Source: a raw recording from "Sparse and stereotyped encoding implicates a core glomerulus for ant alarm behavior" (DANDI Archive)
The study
The authors image odour-evoked calcium in the antennal lobe, the brain's first smell centre, of living clonal raider ants (Ooceraea biroi). They ask how alarm pheromones are represented across its glomeruli and how alike this is between individuals.

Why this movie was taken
It is one of many recordings in which different ants received an alarm pheromone, a general odorant or paraffin oil (negative control). Here a worker, 98-104 days into adulthood, from the unilateral alarm pheromone set received 0.75% 4-methyl-3-heptanol from 2.3 to 7.3 s. Its transgenes (ObirOrco-QF2, 15xQUAS-GCaMP6s, ie1-DsRed) put GCaMP6s in olfactory sensory neurons, whose axons end in the glomeruli; it brightens as calcium rises. Two-photon imaging of the right lobe; up is lateral, right anterior, though the picture may be rotated or mirrored. Left: fluorescence, dim planes brightened. Right: rise over the first two volumes, black 0% or less, white +150%; falls are not shown. Both are maximum projections of 8 of 33 planes (35-140 µm deep), so depths overlap. Sideways movement was corrected plane by plane; depth drift and bleaching were not, and movement can cause speckle, patches or bright edges. 40 volumes, about 1.2 s apart, 0 to 47.18 s; 0.385 µm per pixel.

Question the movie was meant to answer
Does fluorescence in the antennal lobe change around the odour pulse and, if so, where, when and for how long?

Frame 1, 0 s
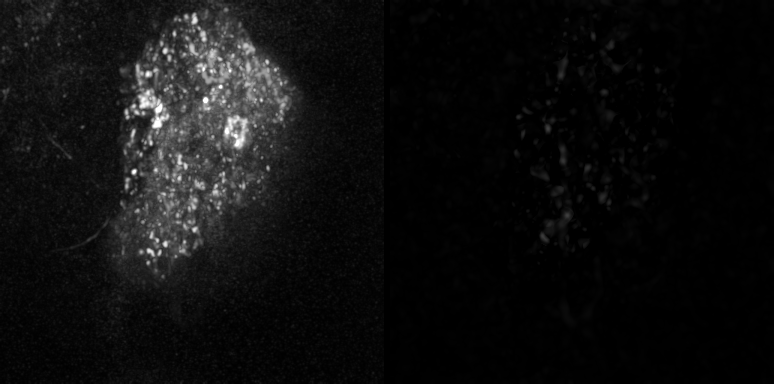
The ant's olfactory sensory neurons sit in the antenna and send their axons into the antennal lobe, where those sharing a receptor generally converge on the same glomerulus. There they synapse onto projection neurons and local interneurons. Odour binding opens receptor channels containing Orco, the neurons spike, and calcium enters their terminals to drive transmitter release. GCaMP6s is expressed only in these sensory neurons, so it reports the input to the lobe rather than its output. Clonal raider ants have about 500 glomeruli, and the coming pulse of 4-methyl-3-heptanol, an alarm pheromone, tests whether that input lights up a few of them or many.

At present the lobe is at rest, about two seconds before odour. Resting GCaMP6s already outlines it as a densely speckled mass of axons and terminals, with especially bright clusters along one edge and a ring-like patch inside that may be the rim of one glomerulus. Bright resting signal could mean more sensor, denser terminals or higher baseline calcium, so it does not mark activity. The rise map holds only faint, scattered flecks, with no whole glomerulus standing out. Because this volume helps define the baseline, these flecks probably reflect noise, slight movement or small spontaneous fluctuations.

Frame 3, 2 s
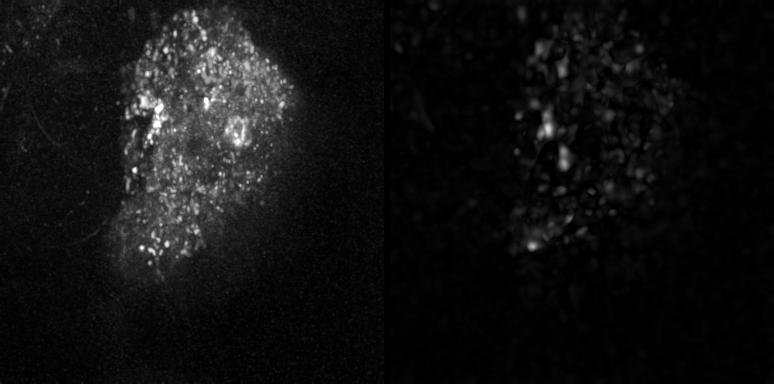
The brain was probably already moving before the pheromone pulse, so the patches now appearing cannot simply be read as sensory neurons answering it. The first two volumes look quiet in the rise map because together they set its baseline. Compared directly, the lobe changed almost as much between 0 and 1 s as between 0 and 2 s, and a thin process outside it was clearer at 1 s than at 0 or 2 s. This third volume starts at about 2.4 s, close to valve opening. It takes about 1.2 s to scan, so its later planes could catch an early calcium rise if odour reached the antenna quickly.

The rise map now shows flecks across the lobe and a few stronger patches: two beside the bright terminal clusters, a compact spot near the top and another at the lower end. At the same time the dark gap beside the clusters widens, the ring-like patch dims slightly, and processes outside the lobe bend. Calcium alone would not displace structures; muscle contraction or haemolymph pumping could. An early response in the strongest patches remains possible, and they would need to persist as glomerulus-shaped signals to support it.

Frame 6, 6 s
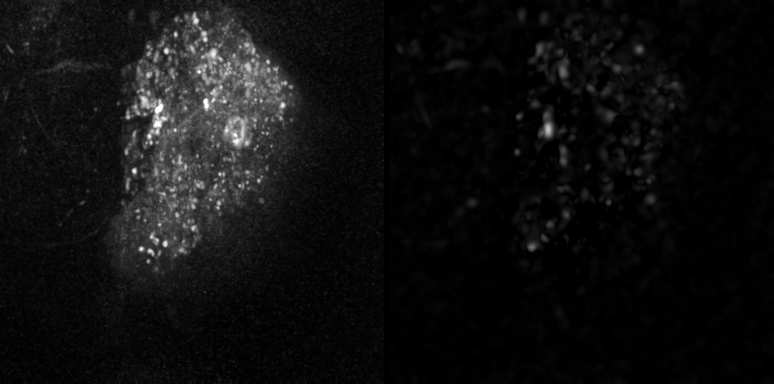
Nearly four seconds into the pulse, the sensory neurons show no broad, sustained calcium rise. That alone says little, because in younger clonal raider ants only a small fraction of glomeruli answers alarm pheromones (PMC11265976). The useful test is whether a few spots rise and hold while odour is on, and none clearly does. Beside the bright terminal clusters, the lower patch peaks at 4 s and then collapses, while the upper one weakens at 5 s and partly recovers by 6 s.

The two best candidates are the compact spot near the top and a smoother patch in the lobe's interior. Both grow until about 5 s and lose roughly half their rise by 6 s. A glomerulus answering and then adapting, or being damped by inhibitory local neurons acting on the terminals, could produce this. However, the compact spot's fluorescence had already fallen by about a third between the two resting volumes. The thin process outside the lobe, last clear at 1 s, also returns at 5 s and remains with its own rise trace, so the tissue is still moving, probably in depth. Both candidates therefore remain unproven.

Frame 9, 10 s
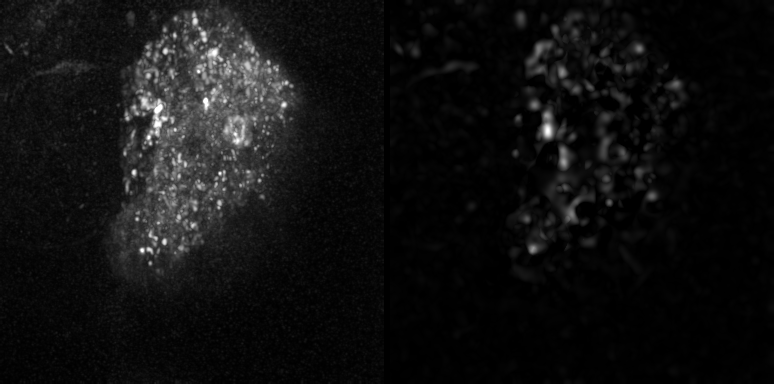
The pheromone pulse has ended at 7.3 s, yet the sensory neurons show neither a shared peak during it nor a shared decline after it. The rise map is patchier at 10 s than at 6 s. The upper patch beside the bright terminal clusters persists, dips at 8 s and is clearly stronger by 10 s, while its lower neighbour appears at 7 s, nearly goes at 8 s and returns at 10 s. Lingering odour and slow GCaMP6s decay could prolong a real response, but not make it flicker like this, and the upper patch arose while the brain was already moving. Displacement therefore still explains it better.

Signal in the lobe's lower half almost vanishes at 7 s, returns as flecks at 8 s and becomes a smooth, irregular area wrapped around a dark hole at 10 s. The compact spot near the top doubles at 8 s and drops back by 10 s. Such flicker, while processes outside the lobe leave changing traces, suggests the brain is still moving. A delayed or offset response in the lower half is possible, but its shape is not clearly glomerular. The interior candidate recovers at 8 s, then fades again, which weakens the adaptation reading.

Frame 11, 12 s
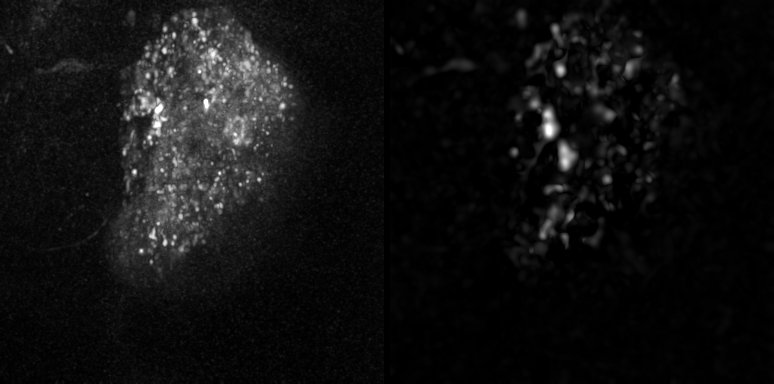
About four to five seconds after the pulse, the sensory neurons show stronger rises at a few spots only, with no shared increase across the lobe. The long-lasting patch beside the bright terminal clusters brightens and lengthens, and its lower neighbour, already back at 10 s, nearly doubles into a broad, bright patch by 12 s. The compact spot near the top also doubles at 11 s and then dims a little. GCaMP6s decay alone would make a response to the pulse fade, so growth this late would need renewed calcium entry, from lingering odour or offset firing, for example.

Further displacement is the simpler explanation. Both patches border a dark area where any falls are hidden, and a thin curved process beside the lobe's lower end, seen before the pulse, is clear again at 12 s, suggesting another shift in depth. The smooth area in the lower half breaks into fragments by 11 s, weakening the case for a delayed response there. The smooth interior patch returns at 11 and 12 s; its coming and going does not track the odour.

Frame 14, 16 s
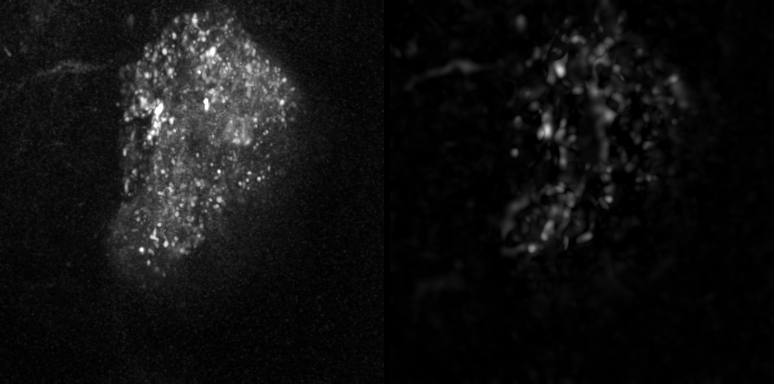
Six to nine seconds after the pulse, the brain appears to be moving back and forth, and the sensory neurons still show no lobe-wide calcium signal. Of the two strong patches beside the bright terminal clusters, the lower shrinks at 13 s, regains nearly its 12 s shape at 15 s, and collapses to a thin streak by 16 s; the upper weakens in step. Repeated calcium entry could make terminals flicker, but recovery of the same outline fits tissue returning to one position better. The 10 s idea of a lasting displacement should therefore become a recurring one. Haemolymph pumping or muscle contraction could drive it, though volumes 1.2 s apart cannot reveal its rhythm.

At 16 s a faint rise lines the lobe's lower margin while the process outside leaves a longer trace, again suggesting movement. The interior patch is steadier from 12 to 16 s, as is a compact spot nearer the top. Slow calcium elevation there remains possible, but neither is clearly tied to the odour.

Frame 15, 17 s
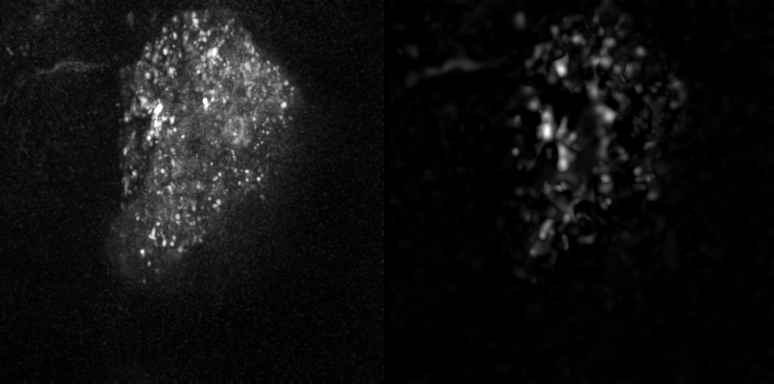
The brain has probably swung again, about ten seconds after the pheromone pulse, and the sensory neurons still show no shared calcium rise. Between 16 and 17 s, the lower patch beside the bright terminal clusters widens again from a thin streak and its upper neighbour brightens, while the faint rise along the lobe's lower margin vanishes. Renewed calcium entry in some terminals and decay in others could do this, but opposite changes within a single volume, with the patch regaining a broader outline, fit tissue moving through the imaged depths better.

The ring-like patch looks slightly more like a ring again in the fluorescence, although its rise map stays dark. Different parts of the lobe may shift unequally, or may only seem to, because its planes are scanned one after another over 1.2 s and can catch one movement at different moments. The compact spot near the top and the interior patch also brighten, the interior patch by nearly half. However, the interior patch ends abruptly against a dark area, as a displaced structure might, so its presence alone does not establish slow calcium elevation.

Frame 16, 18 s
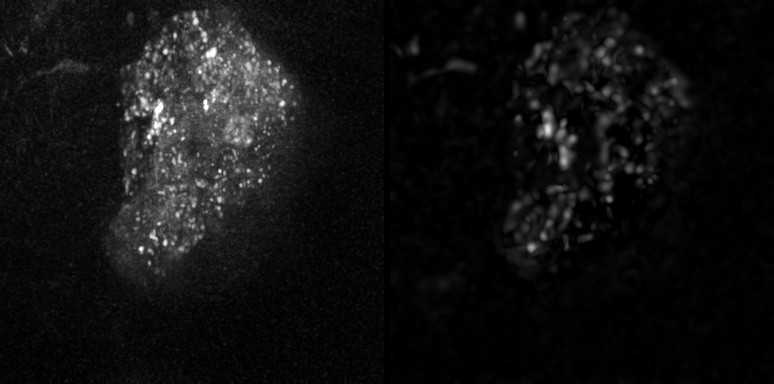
The brain has probably moved again, about eleven seconds after the pheromone pulse, and the sensory neurons still show no shared calcium rise. The compact spot near the top, present in every volume since 2 s, loses about three-quarters of its rise within one volume, and the interior patch loses its brightest end and dims. GCaMP6s released from calcium halves in about 0.8 s at 20 °C (PMC5138832), so even instant clearance would remove only about two-thirds in this time. At the same time, faint rises appear along the lobe's lower margin and opposite upper edge, and the process outside shortens as new fragments appear beside it, so a change in depth explains the set better.

The two patches beside the bright terminal clusters keep their outlines and dim only slightly, so regions either shift unequally or are scanned at different moments of the movement. The steadiness noted earlier for the compact spot and interior patch now counts for less as evidence of slow calcium elevation.

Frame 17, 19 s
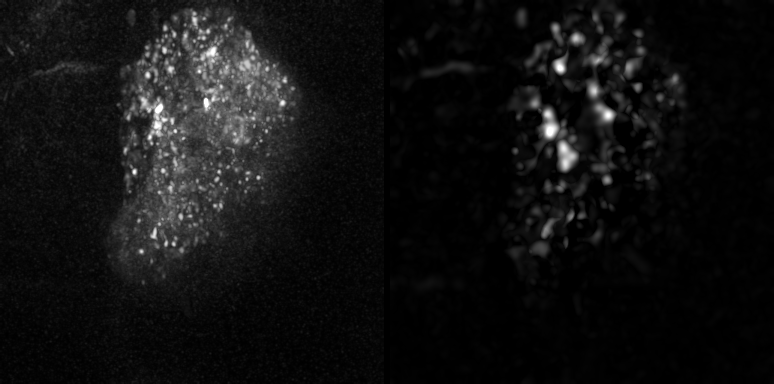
The brain has probably swung back toward its 17 s position, about twelve seconds after the pheromone pulse, and the sensory neurons still show no lobe-wide calcium rise. Within one volume the compact spot near the top returns strongly, the interior patch regains a bright end, and both patches beside the bright terminal clusters broaden and brighten. Meanwhile the faint rise along the lobe's lower margin fades, that along the opposite upper edge stays about as strong, and the process outside lengthens again.

A spontaneous burst shared by several glomeruli could raise calcium in these spots together, and GCaMP6s can rise this fast. However, it would not lengthen a process outside the lobe, and the bright clusters look smaller in the fluorescence even as the rise beside them grows. The near-reversal of the 18 s change therefore favours back-and-forth movement in depth, with nothing linking these rises to the odour.

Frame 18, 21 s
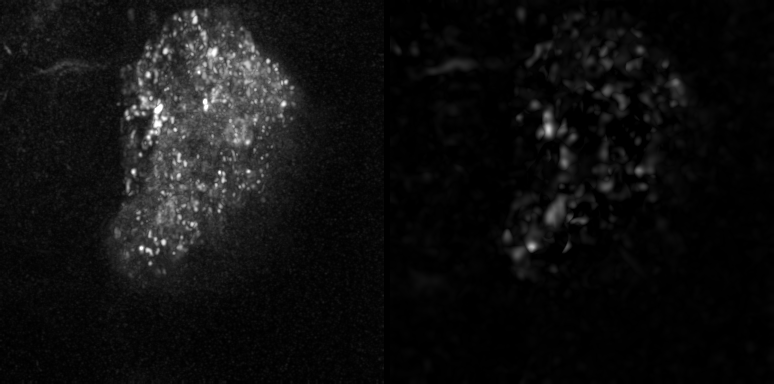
The brain has probably swung partway back toward its resting position, about thirteen seconds after the pheromone pulse, and the sensory neurons still show no shared calcium rise. Within one volume the compact spot near the top loses nine-tenths of its rise, the interior patch breaks into faint fragments, and the lower patch beside the bright terminal clusters shrinks to a dim streak, as it did at 16 s. Its upper neighbour dims but persists. The steepest of these falls are faster than GCaMP6s should manage, and the clusters themselves look larger in the fluorescence, with the dark gap beside them clearer, so terminals elsewhere have not simply gone quiet.

Meanwhile the lobe's lower end gains a smooth, oval rise and a small bright spot, where the fluorescence also shows more bright terminals. A late response of one glomerulus could look like the oval. However, the small spot also came at 16 and 18 s and went at 17 and 19 s, so it alternates with the other patches, which favours different terminals moving into the imaged planes.

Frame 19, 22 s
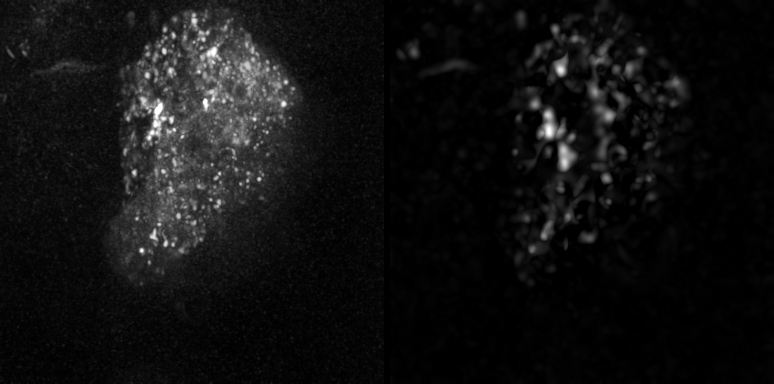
The brain has probably swung out again, more than fourteen seconds after the pheromone pulse, and the sensory neurons still show no lobe-wide calcium rise. Within one volume the compact spot near the top returns, the lower patch beside the bright terminal clusters regains its broad outline, its upper neighbour brightens, and the interior patch re-forms as a chain of smooth spots. At the lobe's lower end the oval rise from 21 s breaks up and its small bright spot fades by more than half, while the fluorescence there loses several bright terminals.

Alternating activity in two sets of glomeruli, perhaps through lateral inhibition, could produce such an exchange, and GCaMP6s decay alone could account for the oval's loss. However, the exchange has now repeated with almost every volume since 16 s, new fragments appear outside the lobe, and the ring-like patch fades. Tissue moving through the imaged depths therefore fits better, and the late single-glomerulus response considered at 21 s now looks unlikely.

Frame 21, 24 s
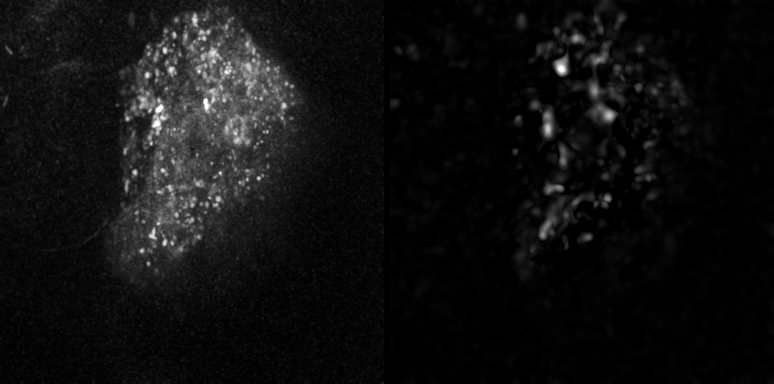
The brain has probably moved slightly back toward its resting position, about seventeen seconds after the pheromone pulse, and the sensory neurons still show no lobe-wide calcium rise. At 23 s the compact spot near the top and the interior patch lose about half their rise, while the small spot at the lobe's lower end returns. By 24 s the lower patch beside the bright terminal clusters has shrunk to a dim streak and its upper neighbour has narrowed, while the compact spot and interior patch are bright again. The ring-like patch, probably a glomerular rim, is clear again in the fluorescence but has no matching rise. The thin curved process reaches the lobe's lower margin, also without a clear rise trace, as expected if both were already present at baseline.

The compact spot and lower patch, which rose and fell together from 18 to 22 s, now part ways. Independent activity in different glomeruli could do this. So could uneven tissue deformation, or a movement that planes scanned one after another catch at different moments, so a simple two-position swing no longer describes it.

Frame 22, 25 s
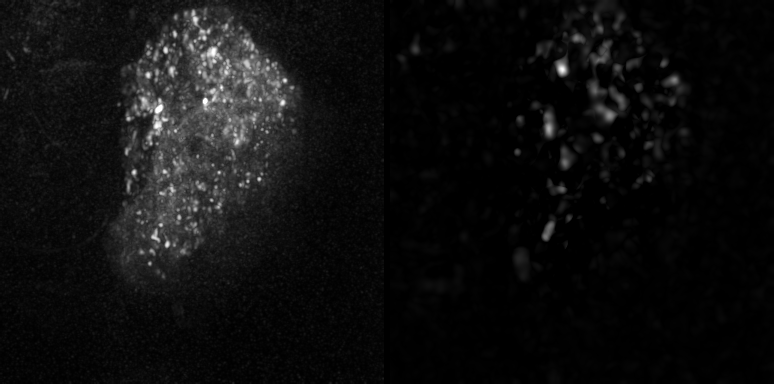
The brain has probably shifted again without moving clearly nearer to or farther from rest, about eighteen seconds after the pheromone pulse, and the sensory neurons still show no shared calcium rise. Within one volume most of the rise in the lobe's lower part disappears, leaving a rod-shaped spot. Small spots emerge along the opposite upper edge, where a few terminals also stand out in the fluorescence. Calcium falling in one set of glomeruli as it rises in another could produce this exchange. However, the curved process that reached the lower margin at 24 s fades and new faint traces appear outside the lobe, so movement through the imaged depths fits better. The ring-like patch stays recognisable, so that part of the lobe remains close to where it began.

The lower patch beside the bright terminal clusters regains only part of its width, the interior patch dims, and the compact spot and upper patch weaken by about a fifth. Slow calcium elevation in the last two remains possible, but nothing ties it to the odour.

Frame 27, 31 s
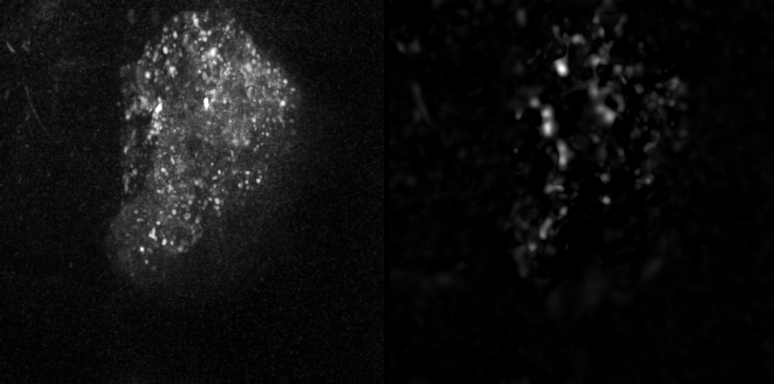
The brain has probably rocked twice toward its resting position and away again, about 20 to 24 seconds after the pheromone pulse, and the sensory neurons still show no sustained lobe-wide calcium rise. The compact spot, interior patch and lower patch beside the bright terminal clusters dim together at 27 s, recover at 28 s, dim again at 29 s and strengthen by 31 s. Bursts shared by many glomeruli could do this, and most of these falls are within what GCaMP6s decay allows. However, the lobe's whole pattern of terminals looks most like the start in just the volumes where the rises fade, as repeated movement predicts. A thin process outside the lobe also strengthens with its own rise trace at 28 and 31 s, and a diffuse rise spreads below the lobe from 30 s.

The near-blank volumes are informative: slow calcium elevation should survive a return toward rest, so it now looks unlikely in the compact spot and interior patch. The upper patch persists throughout, but the fluorescence there has been no brighter than at rest since about 26 s, so incomplete return explains it better than lasting calcium. The ring-like patch blurs again at 31 s as the strong rises return.

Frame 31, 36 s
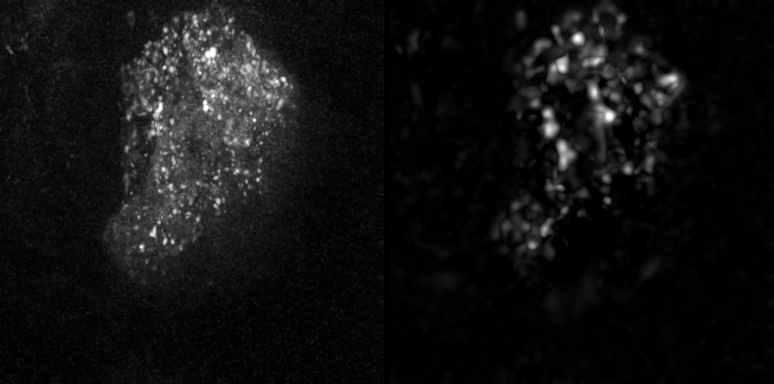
The brain has probably dipped toward rest and then swung to an unusually large displacement, 24 to 29 seconds after the pheromone pulse. The compact spot, interior patch and lower patch beside the bright terminal clusters dim sharply at 34 s and recover their outlines by 35 s. The upper patch again persists. That dip is not a full return, because faint rises remain near the top and the ring-like patch is less distinct.

At 36 s the rise becomes the most extensive of recent volumes, filling much of the upper lobe, brightening its far edge and adding a cluster at the lower end. Spontaneous firing across many sensory neurons could do this, and GCaMP6s can rise this fast. However, a dark cleft opens among the upper terminals, the lower end bulges slightly outward, the process outside fades, and a broad dark area remains beside the lower end. Movement is therefore likelier, and such a late surge has no clear link to the odour.

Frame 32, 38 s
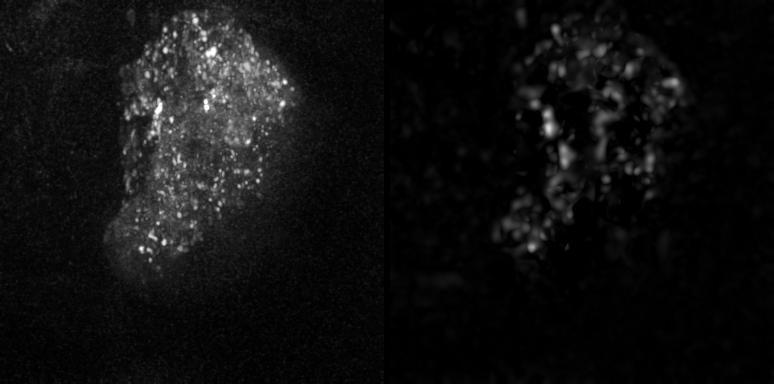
The brain has probably settled partway back from its large 36 s displacement, about 30 seconds after the pheromone pulse, and the sensory neurons still show no shared calcium rise. Within one volume the widespread rise in the upper lobe fades, the compact spot near the top shrinks to a faint remnant, and the interior patch loses its brightest point but keeps a dim stem. A brief burst across many neurons could end like this, since the compact spot and interior patch each lose about two-thirds of their rise, close to the fastest GCaMP6s itself allows. But a new arc also appears above that stem, and a faint ring-shaped rise forms below the lower patch beside the bright terminal clusters, so terminals are probably being rearranged within the imaged planes.

Both patches beside the clusters keep their outlines, the upper dimming least, and some rise remains at the lower end. This uneven retreat fits local deformation, or one movement caught at different moments by successive planes. Lasting calcium in the upper patch is not excluded, but the fluorescence there is still no brighter than at rest.

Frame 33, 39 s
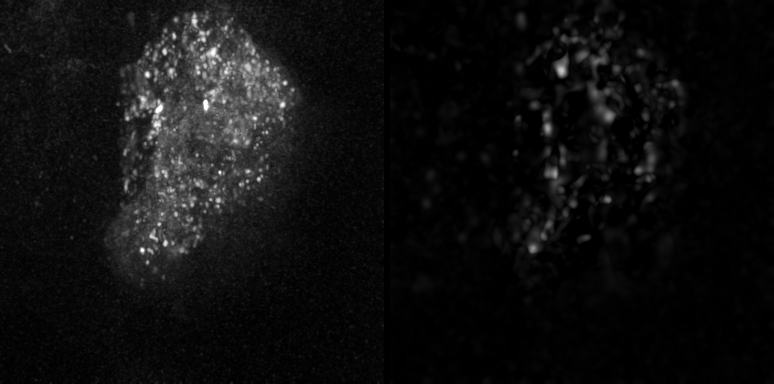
The brain has probably shifted again, about 32 seconds after the pheromone pulse, and the sensory neurons still show no shared calcium rise. Within one volume the lower patch beside the bright terminal clusters breaks into thin streaks with a small blocky spot below, and the ring-shaped rise beneath it loses its outline. The lobe's far edge and lower end dim as well. Meanwhile a bright spot appears near the top, perhaps the compact spot returning or a neighbour, and the interior patch brightens at its upper end as its stem fades.

Independent firing and decay in different glomeruli could produce such a mixture. However, patches that split and change outline within about a second fit terminals moving through the imaged planes better, and the dark gap beside the clusters also looks wider in the fluorescence. The upper patch, until now the most persistent, narrows and dims clearly, which weakens the case for lasting calcium there without excluding it.

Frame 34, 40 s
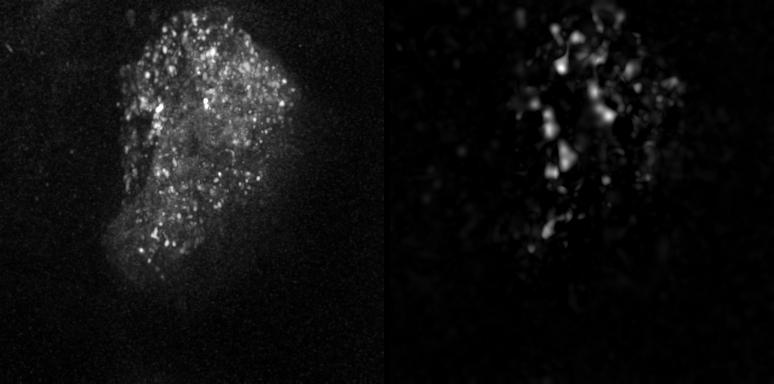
The brain has probably swung back toward the displaced position it has visited repeatedly, about 33 seconds after the pheromone pulse, and the sensory neurons still show no lobe-wide calcium rise. Within one volume the lower patch beside the bright terminal clusters re-forms from thin streaks into a broad wedge, its upper neighbour widens and brightens, and the interior patch becomes two bright, linked spots. The spot near the top brightens but keeps its tapered outline, so it is probably the compact spot returning. The blocky spot below the lower patch strengthens too, so it is not merely a fragment of that patch.

Spontaneous firing shared by several glomeruli could raise these spots together, and GCaMP6s can rise this fast. However, the rise along the lower part of the lobe's far edge fades while its upper part brightens slightly, and at the lower end one spot is replaced by another nearby, so terminals moving through the imaged planes fit better. The upper patch's quick recovery suggests that its weakening at 39 s was also largely movement, making that dip poor evidence for or against lasting calcium.

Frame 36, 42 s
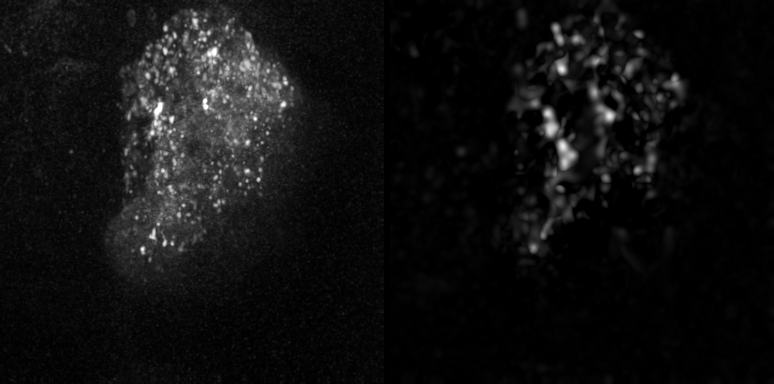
The brain has probably shifted at 41 s without nearing its resting position and swung farther out by 42 s, about 35 seconds after the pheromone pulse. The lower patch beside the bright terminal clusters narrows and then regains a broad, brighter outline, and its upper neighbour dims before enlarging. The interior patch dims, gains a faint tail and recovers, while the compact spot near the top changes little.

By 42 s weaker rises also spread through the upper lobe, along its far edge and toward the lower end, the widest spread since 36 s. Spontaneous firing across many sensory neurons could do this. However, the blocky spot beside the lower patch fades as that patch grows, the fluorescence loses terminals in the lower lobe where the rise map is dark, and faint traces below the lobe change shape. Terminals moving unevenly through the imaged planes therefore fit better, and nothing links this late spread to the odour.

